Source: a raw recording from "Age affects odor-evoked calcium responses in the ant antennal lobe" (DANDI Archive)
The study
The authors image odour-evoked calcium signals in the antennal lobe of living clonal raider ants (Ooceraea biroi), about two weeks old (nurse-like) or two months old (forager-like), to ask whether odour coding differs with age. The stimuli are five general odorants, two alarm pheromones or paraffin oil solvent; odours are at 3% or 48%.

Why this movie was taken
It is one of many recordings in that collection, not chosen for what it shows. A 61-day-old worker (clonal line B; ie1-DsRed, ObirOrco-QF2, 15xQUAS-GCaMP6s) received 48% ethylpyrazine, a general odorant, triggered from 2.4 to 7.4 s. GCaMP6s reports calcium in Orco-positive olfactory sensory axons in the glomeruli. Two-photon, right lobe, up lateral, right anterior. Top row: mean of 4 planes 25-70 µm deep; bottom: 4 planes 85-130 µm deep. Left: fluorescence, contrast set separately for each row. Right: change from the first 3 volumes (dark grey none, brighter a rise, black a fall). 40 volumes, 1.21 s apart, 0-47.18 s; 0.385 µm per pixel. Only 8 of 33 planes are used, so glomeruli elsewhere are missed. Planes are aligned in x and y only; depth shifts can cause flicker or mottling, and bleaching slow dimming.

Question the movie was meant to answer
Does calcium in the imaged glomeruli change around the ethylpyrazine stimulus in this older ant and, if so, where, when and for how long?

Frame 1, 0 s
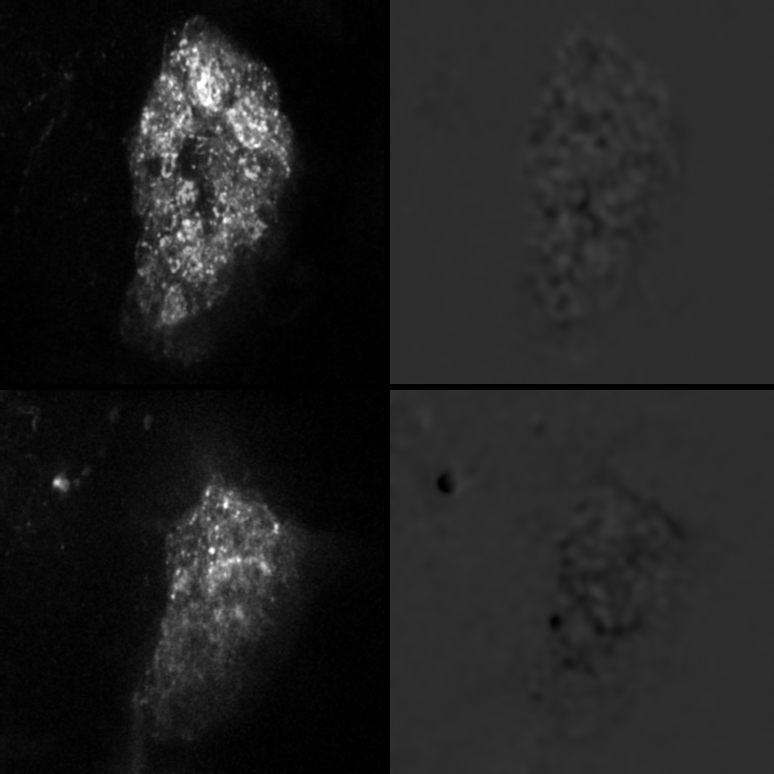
This is the right antennal lobe of a living worker, the first relay for smell in the ant brain. Olfactory sensory neurons in the antenna send axons here, and in insects those sharing a receptor generally converge on the same glomerulus, where they synapse onto projection neurons and local interneurons. Clonal raider ants have about 500 glomeruli, most supplied by Orco-positive neurons. Odour binding opens receptor-Orco channels, spikes travel down the axons, and calcium entering the terminals should brighten GCaMP6s, so the signal reports sensory input rather than the lobe's output. Ethylpyrazine will test which glomeruli this older ant recruits, and for how long.

The lobe is now at its pre-odour baseline. In the shallow planes axon terminals form granular, rounded tangles, the brightest toward the anterior and lateral side, around a darker centre; the deeper planes show a more fibrous, less clearly divided neuropil. Resting brightness depends on axon density and sensor expression as well as calcium, so bright glomeruli are not necessarily active ones. The change maps show only fine mottling, with no whole glomerulus rising. Because this volume is part of its own reference, that flatness is partly built in. The compact dark spots in the deeper map, one outside the lobe, probably reflect small tissue shifts.

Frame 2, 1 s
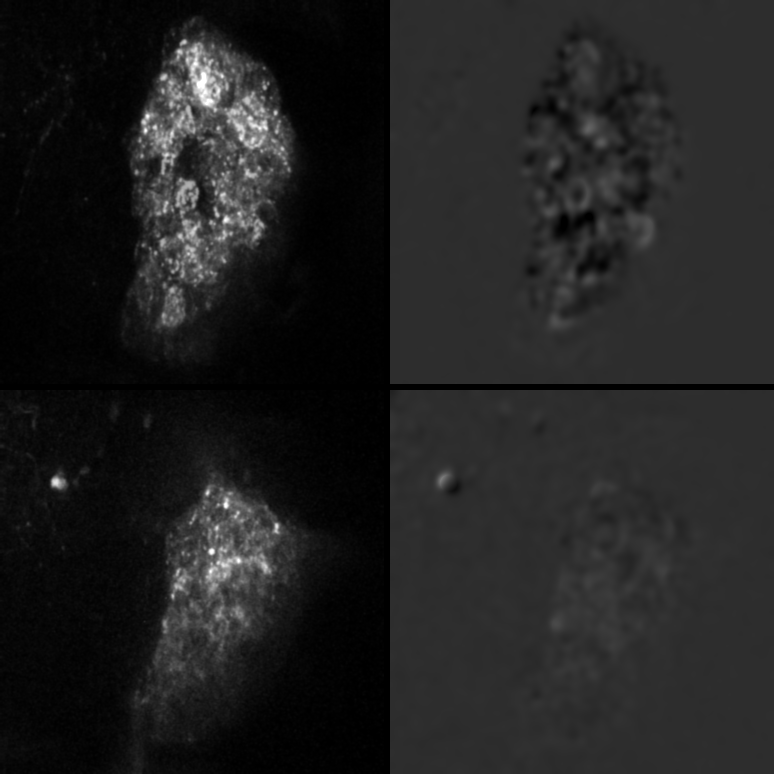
The lobe is still at its pre-odour baseline, and the axons have most likely moved in depth rather than changed their calcium. Ethylpyrazine is not triggered for about another second. In the shallow planes, a rounded tangle of terminals beside the dark centre now stands out as a compact glomerulus, while its neighbours lose or change their granular outlines. The change map shows rises and falls side by side, several as thin rims or partial rings around glomeruli. Calcium entering the terminals of one receptor type should instead brighten much of its glomerulus. Olfactory neurons do fire spontaneously, so a small real fluctuation cannot be excluded.

The deeper neuropil barely changes, and the bright spot outside the lobe now has a bright-dark edge pair, as a small displacement would give. Haemolymph pumping or muscle contraction probably nudges the brain. A true odour response will have to outlast and exceed this mottling and fill a glomerulus.

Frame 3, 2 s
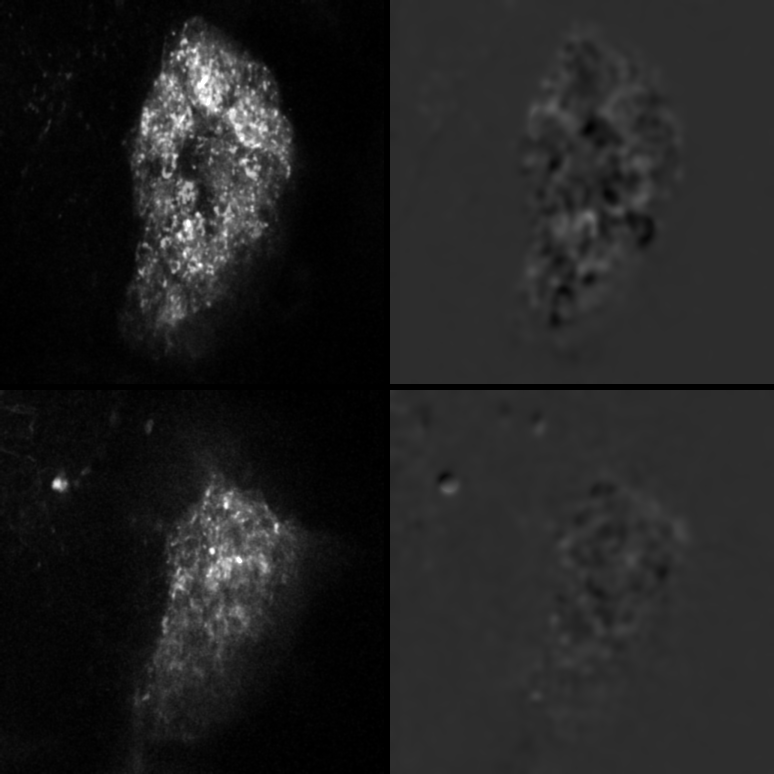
The sensory axons still show no recognisable odour response, although this volume falls almost exactly at the ethylpyrazine trigger. Vapour must still reach the antenna, spikes must travel down the axons, and GCaMP6s rises over a few hundred milliseconds, so an unchanged lobe is plausible here.

The brain seems to have moved again in depth. In the shallow planes, dense clusters of terminals at the lateral end are now separated by clearer dark gaps, while the compact glomerulus beside the dark centre has lost its sharp outline. In the change map, a rim at the anterior-medial edge that had brightened is now dark, and nearby dark patches have turned bright. The spot outside the lobe also reverses its bright-dark edges. This swap supports motion over calcium, although three volumes compared with their own mean must partly mirror one another. The deeper neuropil gains only fine mottling. From the next volume, the reference is independent.

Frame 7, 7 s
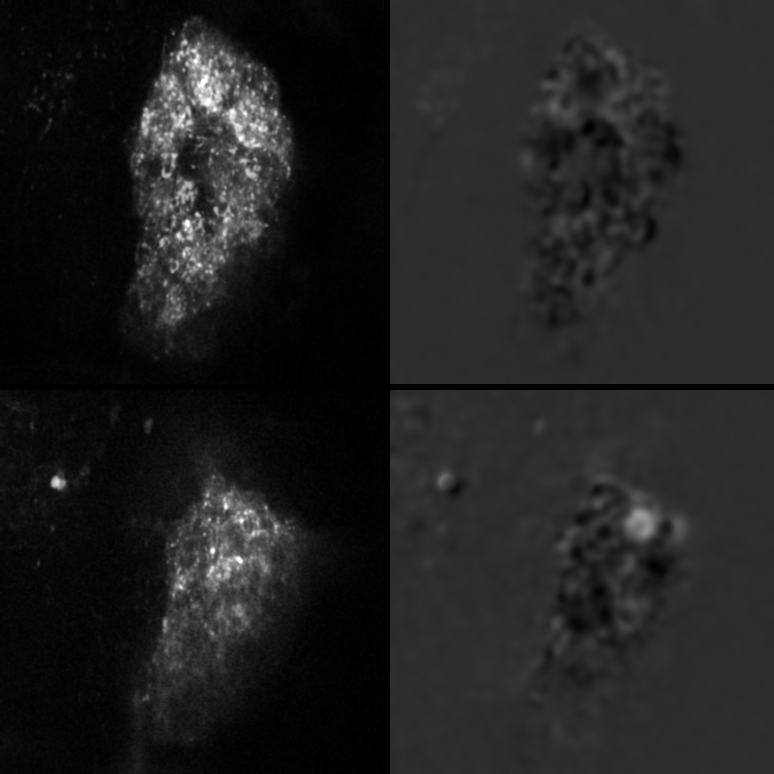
One glomerulus has probably begun to respond to ethylpyrazine, with calcium entering its sensory axon terminals. In the deeper planes, toward the lateral-anterior side of the lobe, a compact round patch shows only a faint rise at 6 s and stands out clearly by 7 s, just before the trigger ends. A smaller, weaker rise lies beside it at the anterior edge. Unlike the earlier rims, the main patch fills a glomerulus-sized area, with a slightly dimmer centre, and has no matching dark side. This suggests activity in axons sharing a receptor, although one strong volume does not exclude a depth shift.

The rise appears some 4 to 5 s after the trigger, probably reflecting vapour delivery as well as receptor activation and sensor kinetics. The shallow glomeruli show no comparable response: their strong mottling at 4 s faded within one volume, as motion would. Dark patches elsewhere in the deep neuropil are irregular and need not mean inhibition.

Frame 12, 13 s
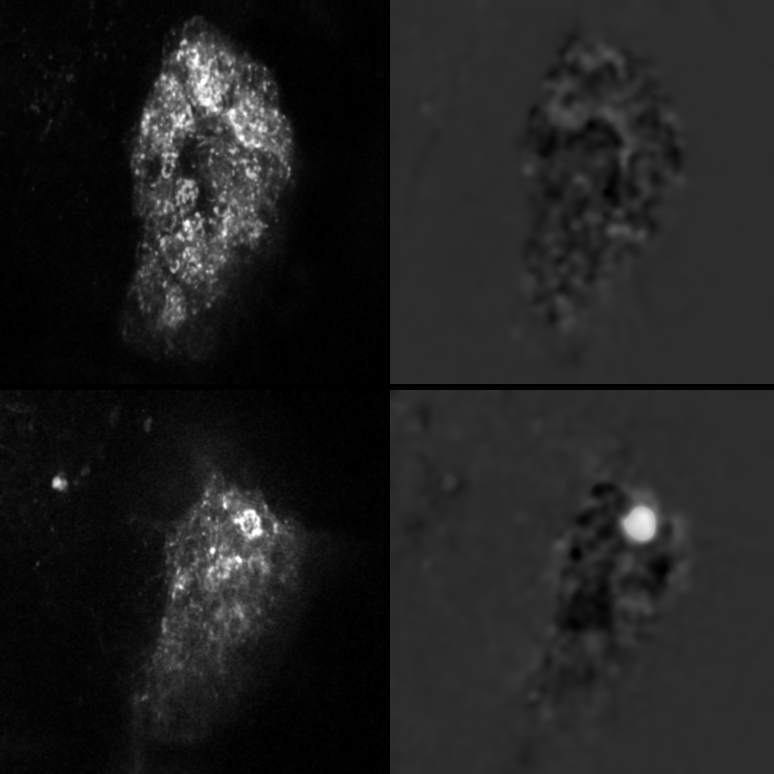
The sensory axons of one glomerulus are now in a strong calcium response that is still growing, so the earlier "probably" can be dropped. In the deep lateral-anterior patch, about 12 µm across, GCaMP6s climbs over several volumes rather than in one jump: about 45% above baseline at 7 s, 80% at 8 s, 105% at 10 s and 140% at 13 s. It climbs smoothly and in place while the spot outside the lobe jitters, which argues against motion. From 8 s GCaMP6s outlines a bright ring around a dim core in the fluorescence itself. In honeybees, stained sensory axons branch mainly in the outer part of glomeruli [PMC4148592]. The core gains about as much in proportion as the ring, so the ring probably shows where terminals lie rather than activity confined to the rim.

The signal is still rising nearly 6 s after the trigger ended. GCaMP6-type sensors release calcium within about a second [PMC5138832], so calcium is probably still entering the axons. Ethylpyrazine that reaches the antenna late would also leave late, and it may linger there or on its receptors.

The weaker anterior neighbour seen at 7 s almost vanishes at 8 s and returns without growing, so it is doubtful as a second response. A ring-shaped patch medial to the active glomerulus brightens by about 15% at 8 to 10 s but is near baseline again by 13 s; as it brightens when the tissue shifts, it is only a weak candidate. Shallow glomeruli still only mottle. Posterior and medial to the active glomerulus, a darkening area could reflect depth drift, bleaching or presynaptic inhibition.

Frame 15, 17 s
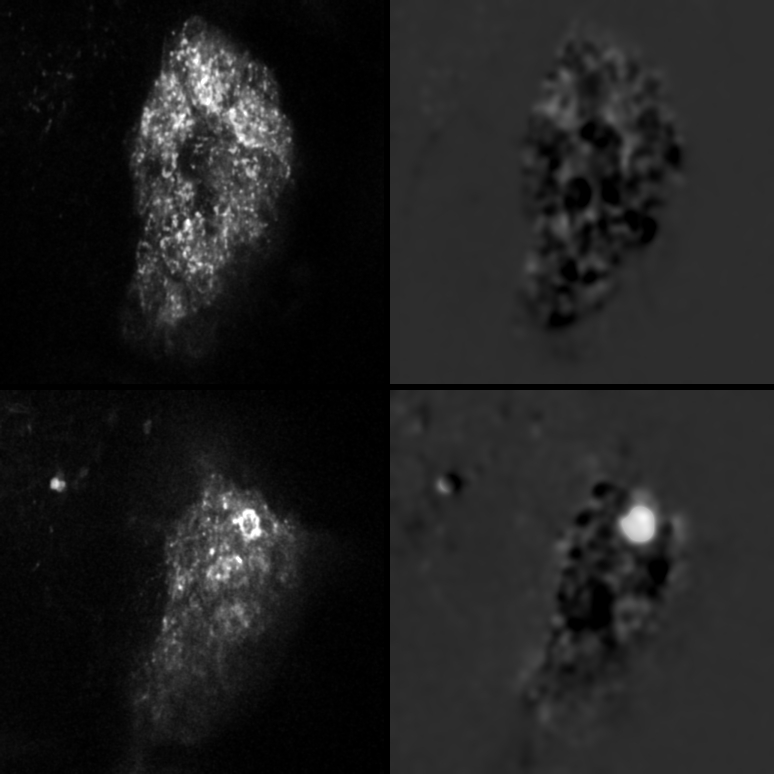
The sensory axons of the one responding glomerulus have reached a calcium plateau, nearly 10 s after the trigger ended. GCaMP6s keeps the bright ring around its dim core, and the rise goes from about 140% at 13 s to about 150% at 16 to 17 s, so continued odour-driven firing remains more likely than slow sensor decay.

The shallow glomeruli lose signal in several rounded patches, but the tissue has probably moved rather than the axons being inhibited. The patches darken partly at 15 s, nearly recover at 16 s and return more strongly at 17 s. The compact glomerulus beside the dark centre loses its outline, as it did before the odour, while the dim ring-shaped glomerulus medial to the active one comes back into view in the deeper planes. The spot outside the lobe shifts at the same moment.

The deep neuropil posterior and medial to the active glomerulus behaves differently. Its darkest part sinks steadily, from about 17% below baseline at 13 s to about 25% at 17 s, without recovering at 16 s when the shallow patches do. Brief movement in depth alone therefore does not explain it; slow local drift, bleaching or presynaptic inhibition could.

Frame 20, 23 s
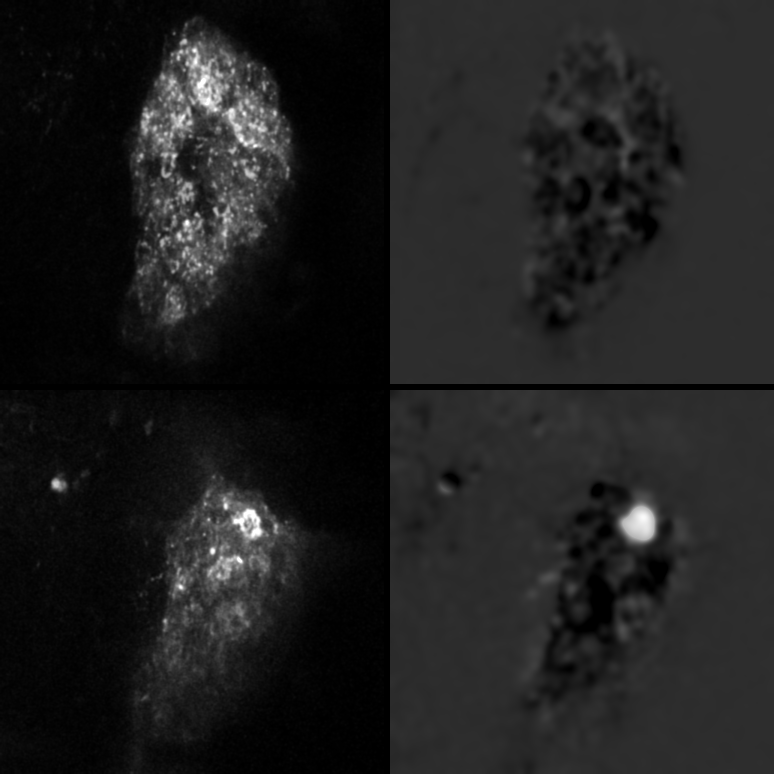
The sensory axons of the responding glomerulus still hold high calcium at 23 s, almost 16 s after the trigger ended. Their GCaMP6s signal stays about 150% above baseline, with no decline from 17 s, and does not spread to neighbouring glomeruli. Such a plateau far outlasts sensor decay, so the axons are probably still firing to lingering ethylpyrazine or slowly deactivating receptors; the movie cannot separate these.

The shallow glomeruli still show no response. Their dark patches mostly fade at 18 to 19 s, return at 22 s and weaken again, while the dim deep glomerulus medial to the active one reappears at 22 s, as repeated movement in depth would produce.

At 18 s the spot outside the lobe nearly matches its baseline and the shallow mottling is weak, yet the deep patches posterior and medial to the active glomerulus stay dark, so their loss is lasting. Bleaching, slow local drift or presynaptic inhibition by local interneurons all remain possible.

At the posterior edge of the deep neuropil, a few bright points and a thin process appear abruptly between 22 and 23 s. These are probably fine axons coming into focus, because a response to the odour would be expected to build up nearer the time the glomerulus did.

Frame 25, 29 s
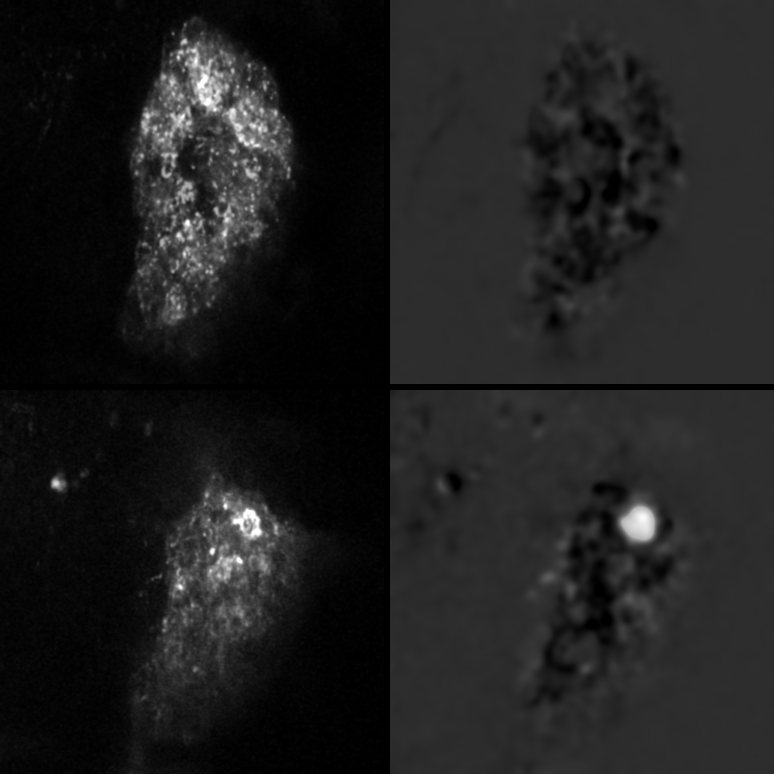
The sensory axons of the responding glomerulus still hold high calcium at 29 s, nearly 22 s after the trigger ended. GCaMP6s fills the same compact patch without clear shrinkage or spread, although its near-white display could hide a slight decline. So these axons show little sign of adapting or returning to rest, and lingering ethylpyrazine or slow receptor deactivation remain the likeliest causes.

No second glomerulus joins in. The shallow glomeruli only mottle, with dark patches that soften by 25 to 27 s and partly return by 29 s.

The deep neuropil medial to the active glomerulus stays dark even at 28 s, when the spot outside the lobe again nearly matches its baseline, but lightens in places at 29 s as that spot shifts. Motion therefore modulates this darkening without fully explaining it. Its patchiness and partial reversals argue against uniform bleaching alone; local drift or presynaptic inhibition could contribute, but the movie cannot tell them apart.

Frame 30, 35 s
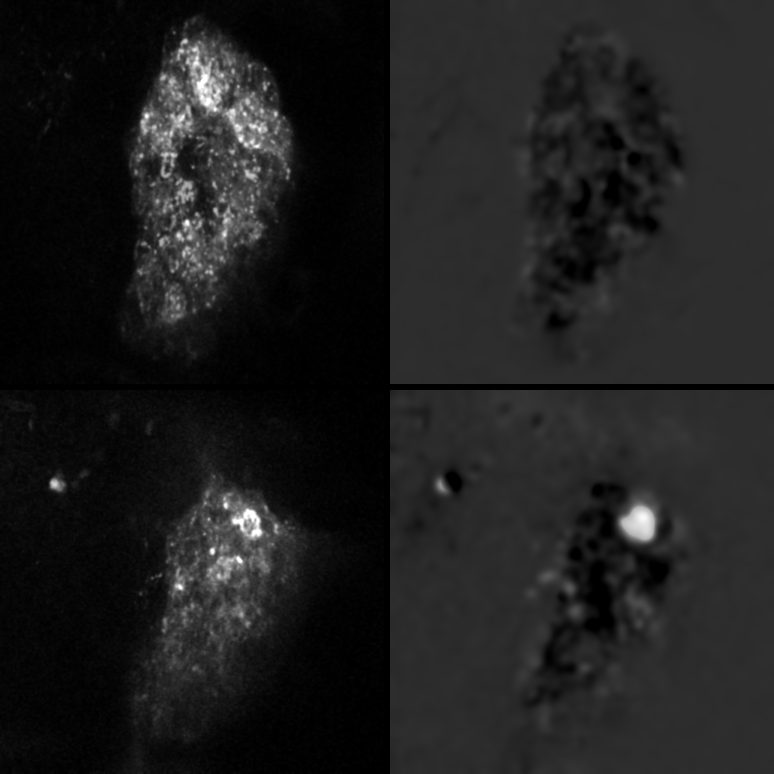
The responding glomerulus did not visibly change: its sensory axons still hold high calcium at 35 s, nearly 28 s after the trigger ended, and no neighbouring glomerulus joins them. GCaMP6s keeps the same bright ring and the rise fills the same compact patch while the tissue around it jitters. The drive onto this receptor type has therefore probably not ended. The high 48% dose makes lingering ethylpyrazine plausible, but slow receptor deactivation would look the same.

The deep neuropil medial to this glomerulus darkens most broadly at 31 and 33 s, just when the spot outside the lobe nearly matches its baseline, and lightens in places at 30, 34 and 35 s as that spot shifts. Brief movements thus seem to mask part of the loss rather than create it. Bleaching, slow local drift and presynaptic inhibition remain unresolved, since that spot cannot report local depth.

The shallow axons still show only shifting dark patches, without a whole-glomerulus rise.

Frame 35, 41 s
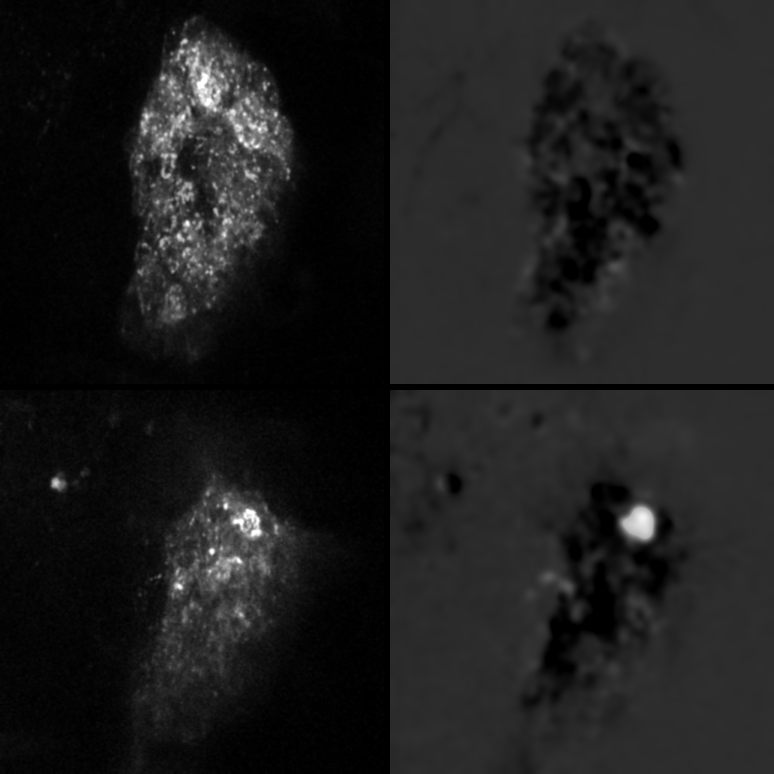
The responding glomerulus is still held active: its sensory axons keep high calcium at 41 s, about 34 s after the trigger ended, and no second glomerulus clearly joins them. GCaMP6s marks the same ring. The rise eases slowly, from about 144% above baseline at 35 to 36 s to about 131% at 41 s. The unresponsive deep neuropil dims by a similar fraction over the same time, so this need not mean that the axons are returning to rest. The response is still confined to one glomerulus, as expected if ethylpyrazine mainly drives one receptor type among those imaged, though most planes are not shown.

The deep neuropil around it is darker at 36, 38 and 41 s and a little lighter at 39 and 40 s, so tissue position probably modulates it. The spot outside the lobe is now mostly dark, with little bright edge left. Inhibition within the lobe would not readily explain that loss, so bleaching or depth drift probably contributes to the dimming, without ruling out presynaptic inhibition inside the lobe. The shallow axons only mottle, darkening again by 41 s.

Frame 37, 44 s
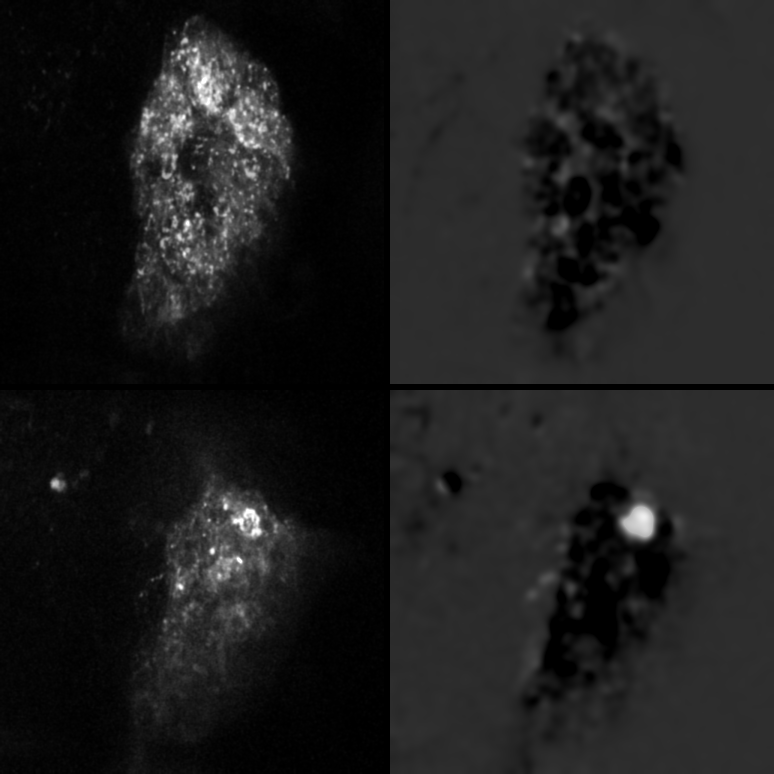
The sensory axons of the responding glomerulus still hold high calcium at 44 s, more than 36 s after the trigger ended, with GCaMP6s marking the same ring and the rise filling the same patch. The rise has slipped to about 126% above baseline from a plateau near 150%, but the unresponsive deep neuropil has dimmed at least as much in proportion, so the slow loss looks like bleaching or drift and drive onto this receptor type probably continues.

No second glomerulus joins it. A faint, diffuse rise along the anterior-medial edge of the shallow lobe at 42 s is nearly gone by 44 s, more like tissue movement than an odour response.

Many shallow glomeruli now dim together, including the compact one beside the dark centre and a cluster at the medial end, while the deep neuropil darkens on most sides of the active glomerulus, to about 23% below baseline on average. So sudden a loss in the shallow glomeruli points to the brain moving in depth, on top of slower dimming that bleaching could explain. Broad presynaptic inhibition remains possible, but it would have to leave the strongly driven axons largely unaffected.

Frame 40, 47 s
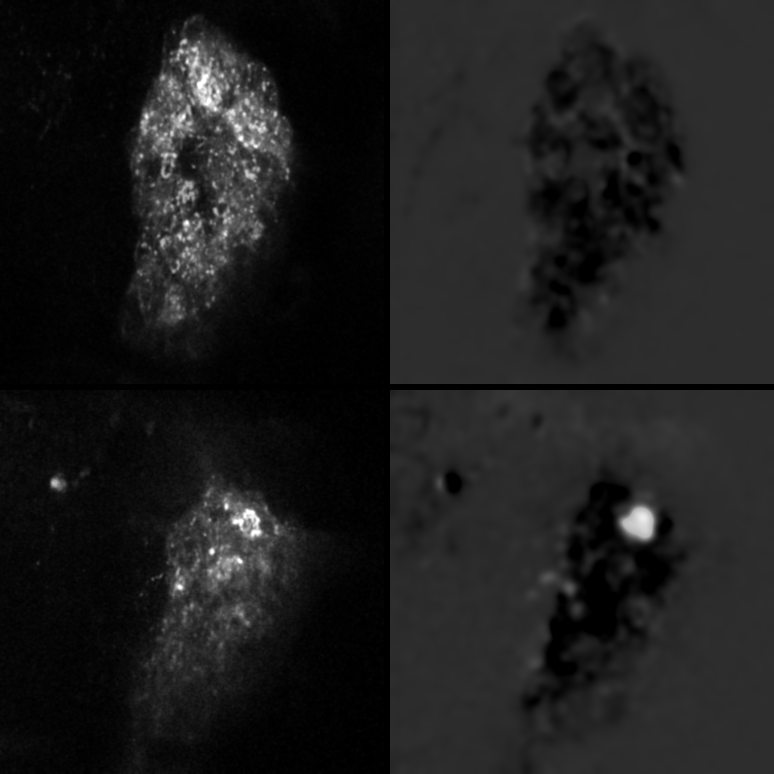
The sensory axons of the responding glomerulus still hold high calcium as the recording ends, nearly 40 s after the trigger ended. GCaMP6s marks the same ring, with a rise still about 123% above baseline. That is some 12% less fluorescence than at the plateau, a loss the unresponsive deep neuropil shares. The return to rest was therefore not captured.

Around it, tissue movement again changes the background. At 45 s the deep neuropil reaches its darkest, about 27% below baseline on average, the spot outside the lobe goes fully dark and even the active glomerulus dips to about 112%; all three partly recover by 46 s. The shallow glomerulus beside the dark centre regains its outline and the dimming of the medial cluster eases over the same volume. Such reversals are too fast for bleaching or its recovery, so they are mostly motion. The shallow lobe as a whole has lost about 14% since the start, gradually, which bleaching could explain. The deep neuropil stays darker still, and inhibition remains unproven.

In this older ant, then, calcium clearly rose in one imaged glomerulus after 48% ethylpyrazine, from about 6 to 7 s until at least 47 s. One recording cannot show whether age shapes that response.

